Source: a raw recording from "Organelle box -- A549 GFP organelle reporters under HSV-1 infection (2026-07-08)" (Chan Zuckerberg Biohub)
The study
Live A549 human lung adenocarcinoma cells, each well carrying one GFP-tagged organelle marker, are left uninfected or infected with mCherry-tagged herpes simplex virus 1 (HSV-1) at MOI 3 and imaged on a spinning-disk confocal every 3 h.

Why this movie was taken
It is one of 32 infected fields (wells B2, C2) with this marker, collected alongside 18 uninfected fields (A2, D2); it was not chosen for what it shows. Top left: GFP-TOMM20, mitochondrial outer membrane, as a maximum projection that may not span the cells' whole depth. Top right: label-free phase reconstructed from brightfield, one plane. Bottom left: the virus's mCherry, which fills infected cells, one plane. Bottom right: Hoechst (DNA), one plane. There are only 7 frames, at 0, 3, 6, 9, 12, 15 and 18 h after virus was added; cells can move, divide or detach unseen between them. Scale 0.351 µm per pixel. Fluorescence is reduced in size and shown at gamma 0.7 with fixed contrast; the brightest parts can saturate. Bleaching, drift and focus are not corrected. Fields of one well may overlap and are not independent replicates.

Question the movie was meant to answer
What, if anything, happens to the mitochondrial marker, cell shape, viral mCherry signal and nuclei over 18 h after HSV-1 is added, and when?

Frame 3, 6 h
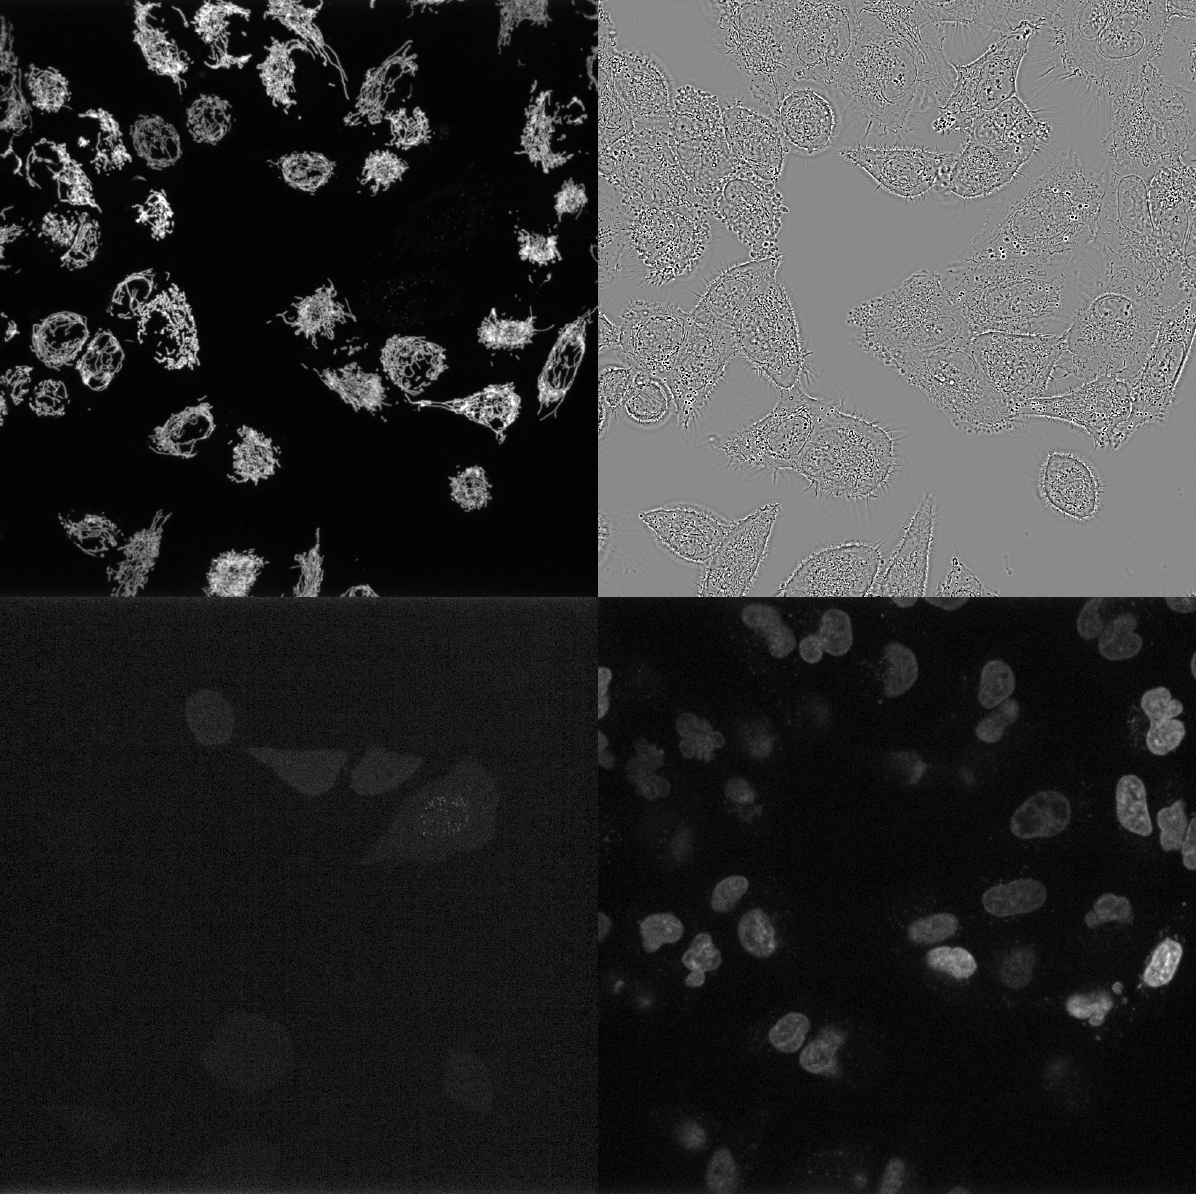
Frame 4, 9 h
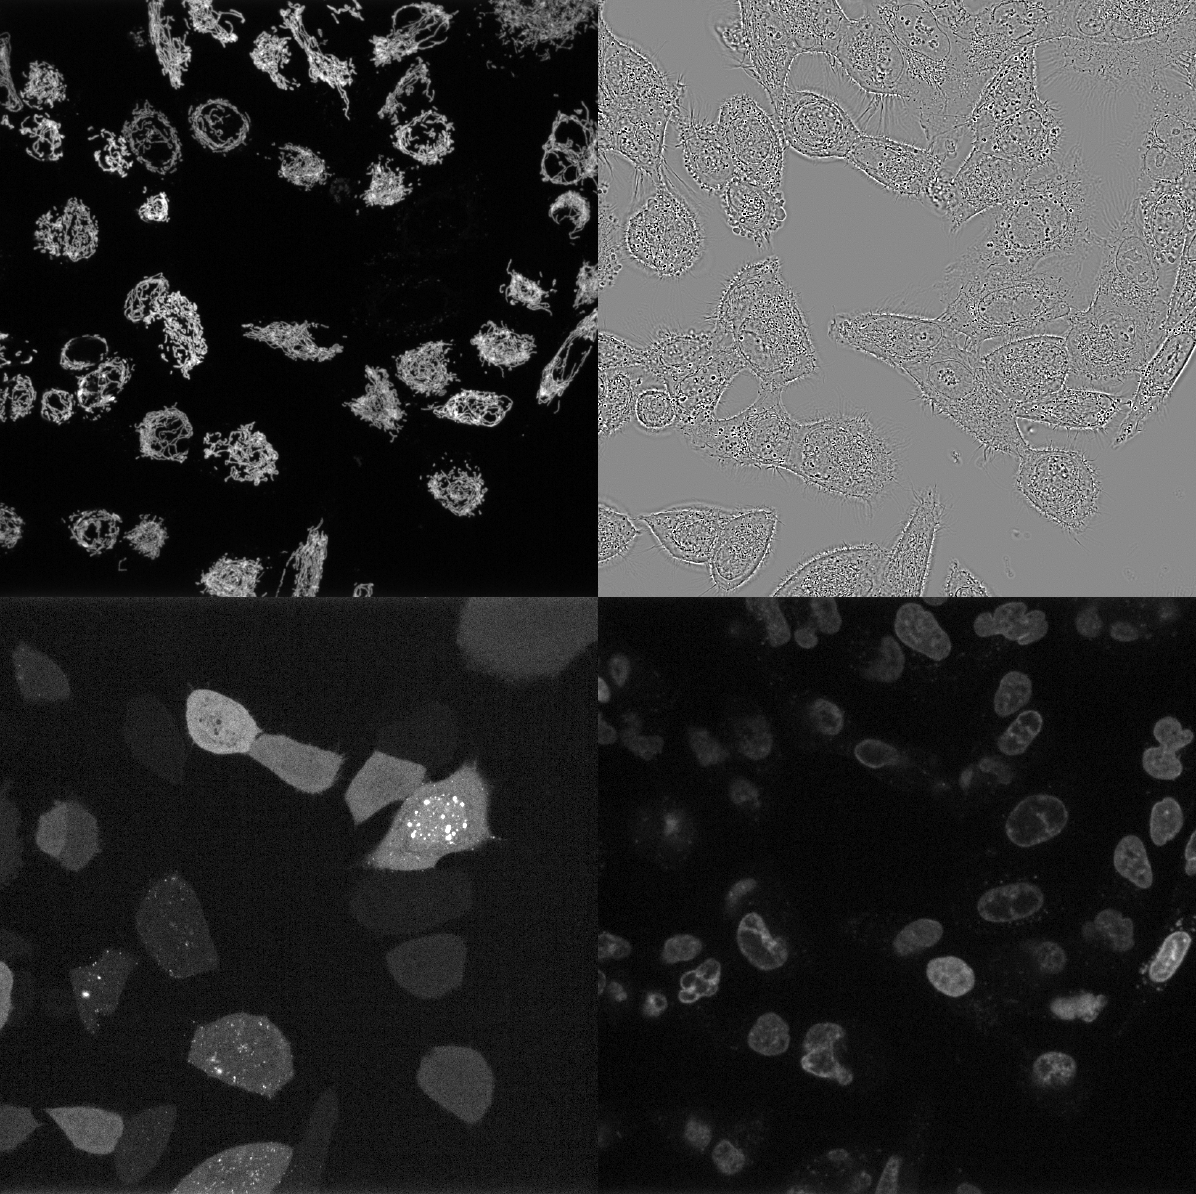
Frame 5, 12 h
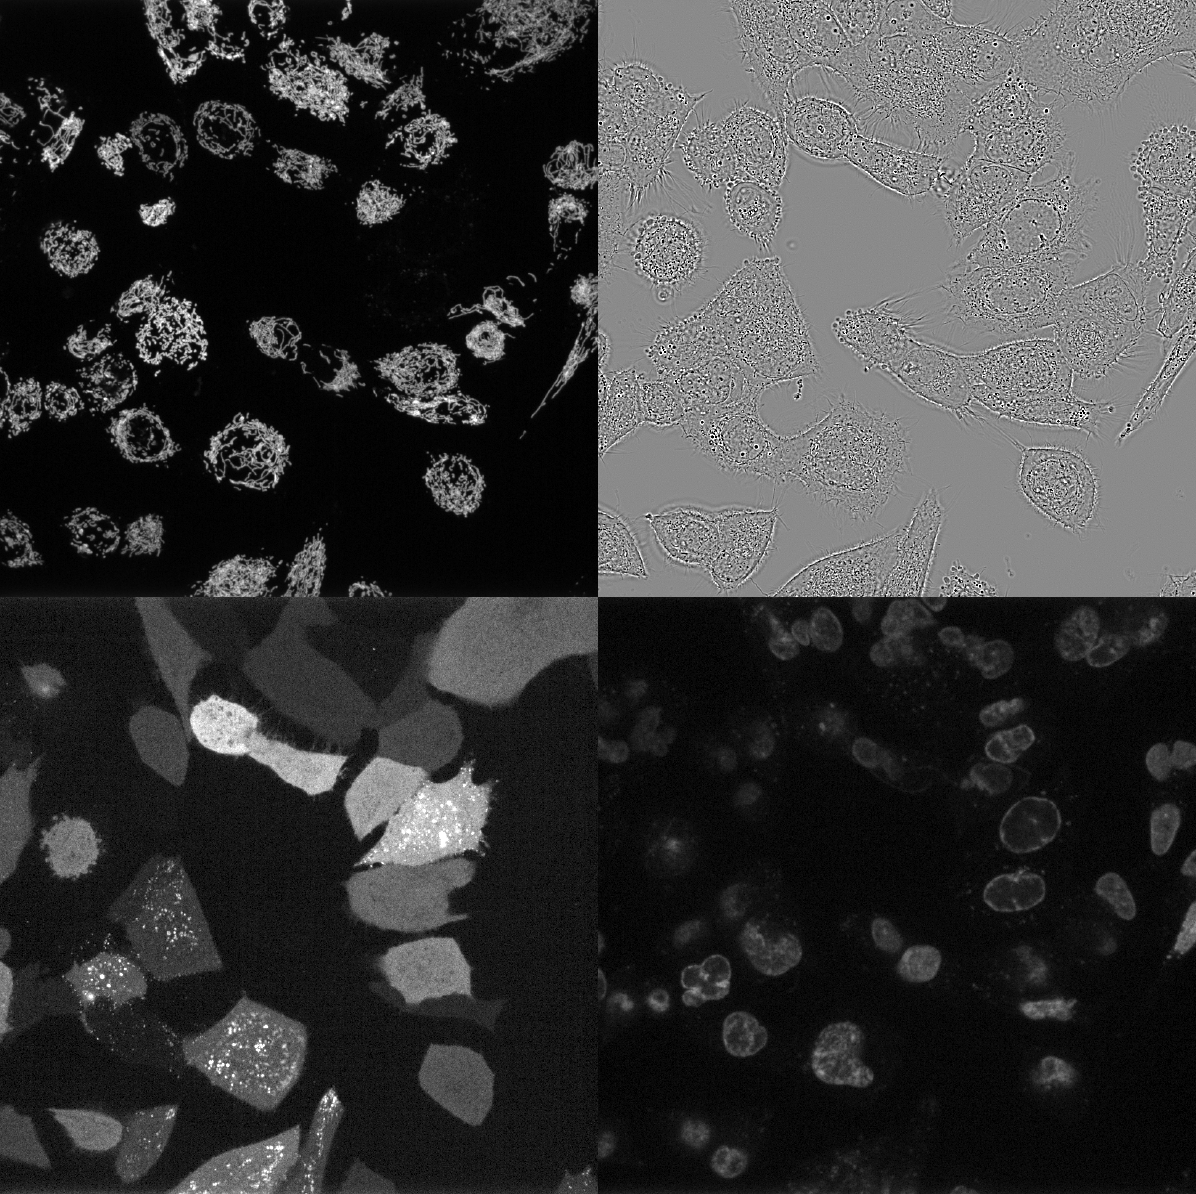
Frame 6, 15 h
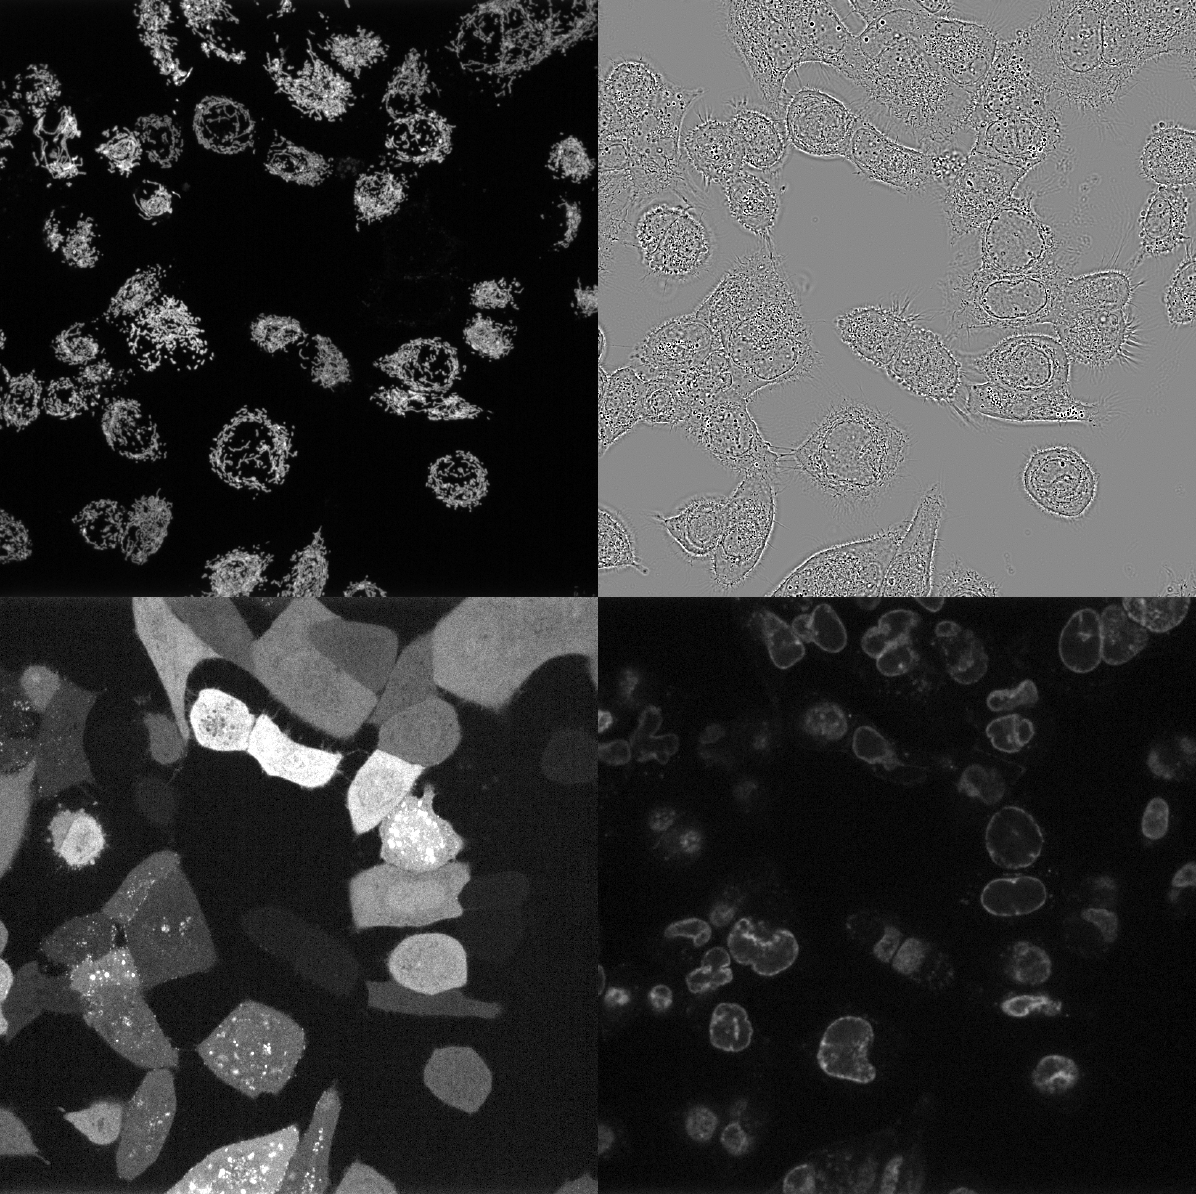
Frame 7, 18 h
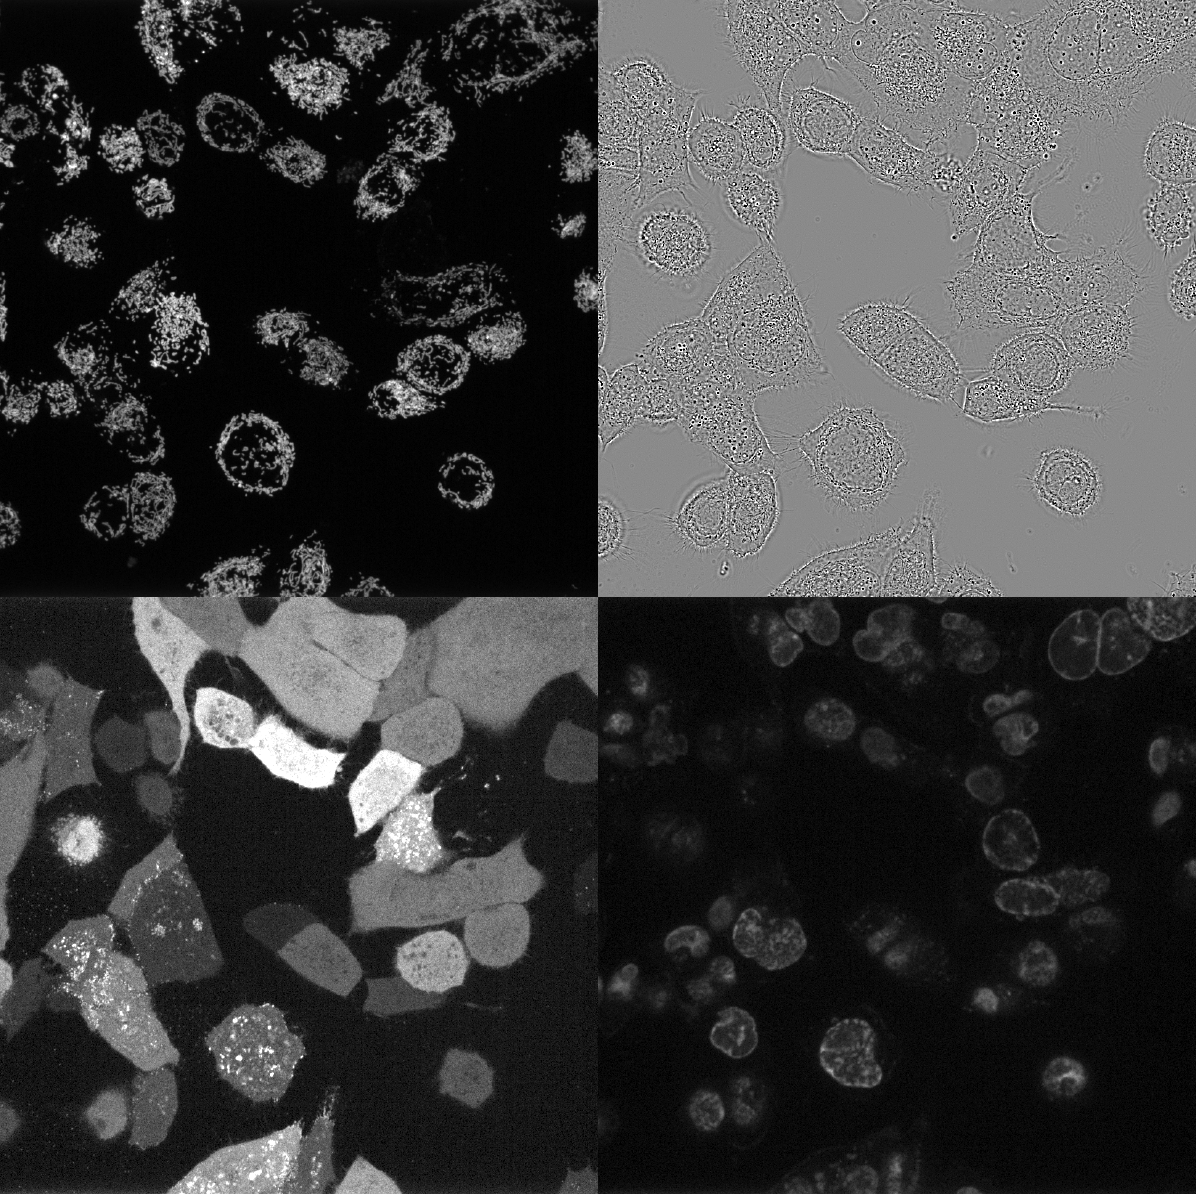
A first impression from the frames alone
Two-content evidence for fusion of infected neighbours: mCherry evens out and GFP-labelled mitochondria enter a GFP-poor cell. Seen: at 15 h the GFP-poor cell is much brighter in mCherry than its neighbour. At 18 h mCherry is even across both at an intermediate level, no internal boundary shows, two nuclei lie side by side, and GFP-labelled mitochondria occupy the formerly GFP-poor area. Inference: a soluble protein and an organelle moved in opposite directions, which favours cytoplasmic mixing over independent brightening of the neighbour. Established: some HSV-1 mutations make infected cells fuse; whether this virus carries one is unknown. The single mCherry plane and the 3 h interval leave overlap possible.

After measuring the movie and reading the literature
Two herpes-infected lung cells appear to merge
Between 15 and 18 hours after herpes virus was added, one pair of touching infected cells, out of 13 pairs of clearly unequal brightness that I measured in four films, became a single evenly bright body with two nuclei and one cell's labelled mitochondria around both, best explained by the two cells fusing.

What cannot be tested first: no z-stack, membrane marker, bleaching or finer time steps are available, and uninfected cells give no usable fusion rate. The claim therefore covers one pair of cells.

Cell A is bright in the virus's mCherry and nearly free of GFP-TOMM20; its neighbour B is the reverse. At 15 h A averages 409 and B 35, with a sharp step between them. At 18 h one body averages 301 and the vertical step is gone. GFP over A, about 4 for three frames, becomes 35.5, and labelled mitochondria reach the far side of A's nucleus. Summed GFP hardly changes (340k to 375k), as expected if B's mitochondria were spread and not newly made. Both nuclei lie in one outline.

Among 21 hand-picked contact pairs in four infected movies, 13 were clearly unequal at 15 h. Four levelled by 18 h, and two of those four, A-C and the top pair, kept a border. So mCherry levelling alone is a poor sign of fusion; independent brightening is ordinary here. Only A-B, 1 of 13, changed in both markers. The upper GFP-poor cell gained nothing (1 of 2 gained). None of three other infected movies has a second two-marker case; a lower-left pair in this field and a bridge in B_2_15 are weaker.

Several measurements do not fit a perfect mixture. mCherry is about 14% lower mid-body than at A's far end and lower where GFP is high; mitochondria are nearly absent from both ends. Summed mCherry rises 22% and area 26%. A line search could not clear the former border because C's border lies beside it. Recent fusion, organelles excluding mCherry and continued expression would explain these, by inference; so would partial overlap in part.

Could projection make it? GFP is a maximum projection and mCherry one plane, so B lying over A could put mitochondria over A. It would not readily make A dim, B rise to match and the step vanish. I give fusion about 90% and overlap 6%. That the virus drove it is inferred, about 75%.

The record mentions no strain and no fusion. The nearest paper opened, PMC5962101, calls fusion rare in HSV-1 infection, and reports that infected cells prefer each other in salubrinal-treated and gKsyn infections. What is left as new is a live two-marker view of one event in A549. The archive's full GFP and phase stacks for this field could settle overlap.

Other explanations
1. Overlap, B sliding over or under A: about 6%. For: projection, one plane, mCherry 13% lower where GFP is high. Against: B's mitochondria must reach the far side of A's nucleus, B must match A as A dims, and the vertical step must vanish.
2. B brightens on its own and the border is missed: about 3%. For: such rises are ordinary (A boxes about 22 to 249 from 9 to 12 h; C 21 to 288 from 15 to 18 h), and levelling with a surviving border happened in 2 of 4 levelled pairs. A drop like A's also occurs without fusion (B_2_0 cell 587 to 416). Against: does not put mitochondria in A.
3. Nanotube transfer of mitochondria plus chance matching: about 1%. Against: amount, and loss of border.
4. A starts making its own GFP-TOMM20: <1%. Against: flat for three frames; summed GFP nearly unchanged.
5. Sisters never fully separated: unlikely, as they differ 12-fold in mCherry and about 70-fold in mean GFP at 15 h.
6. Drift or saturation: excluded.
C reaching AB's level is explained by its own infection; no mitochondrial exchange was seen.

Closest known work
Nearest: PMC5962101 (opened, passages). HSV-1 in Vero and BHK cells; says fusion rarely occurs in HSV-1 infections, that changes in gB, gK, UL20 or UL24, or salubrinal, make cells fuse, and that in salubrinal-treated wild-type and gKsyn infections infected cells prefer to fuse with each other. Same: fusion of infected neighbours by 12-18 h. Differs: fixed cells or flow cytometry, no A549, no live mixing of contents. Left as new: one live event in A549 read by a soluble protein and an organelle together.
PMC12499918 (opened, passages): HSV-1 evolves syncytial variants in Vero; gK mutants form syncytia collectively; not live organelle mixing.
PMC10892784 (opened, passages): hyperfusogenic ANG gB in a virus-free cell fusion assay.
PMC13556964 (opened, passages): review of syncytium-forming HSV-1; no passage on mitochondrial mixing matched.
PMC4664988 (opened, passages): fluorescent alphaherpesvirus review; fusion terms matched only the non-syncytial 17syn+ strain.
PMC9262197 (opened, passages): mitochondria elongate and branch in HSV-1-infected U2OS; no fused-cell mitochondria in the passages read.
PMC6530190 (abstract only): mitochondria in Newcastle disease virus syncytia.
PMC5362504 (abstract only): mitochondrial transfer by nanotubes, a rival mechanism.

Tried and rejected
Automatic plateau segmentation: no usable dim-cell set and split single cells; replaced by hand boxes.
Line search for a residual border (a check returned nothing): finds the known C and top-pair borders (0.68, 0.61), but the A-B window is contaminated by C's border and outer edges, so inconclusive.
Top pair: |log2| 0.92 to 0.09, border remains, mitochondria apart: not fusion.
Lower-left pair: 411/227 to 418/388, no clear border, mitochondria close or intermixed: possible to probable second fusion, but no GFP-poor partner, no drop in the brighter cell, and a dip of 0.73 near its border region at 18 h counts against it.
B_2_15: 420/365 and apart, then 498/515 and bridged: suggestive only.
B_2_0 top left: 587/111 to 416/266, yet step of about 490 to 252 remains: not fusion.
C_2_8: white/long grey pair keeps contrast, 821/248 to 888/397.
Three-cell fusion including C: border present, no exchange seen.
D_2_0 box mean contaminated by neighbours; close-up shows the cell stayed poor.

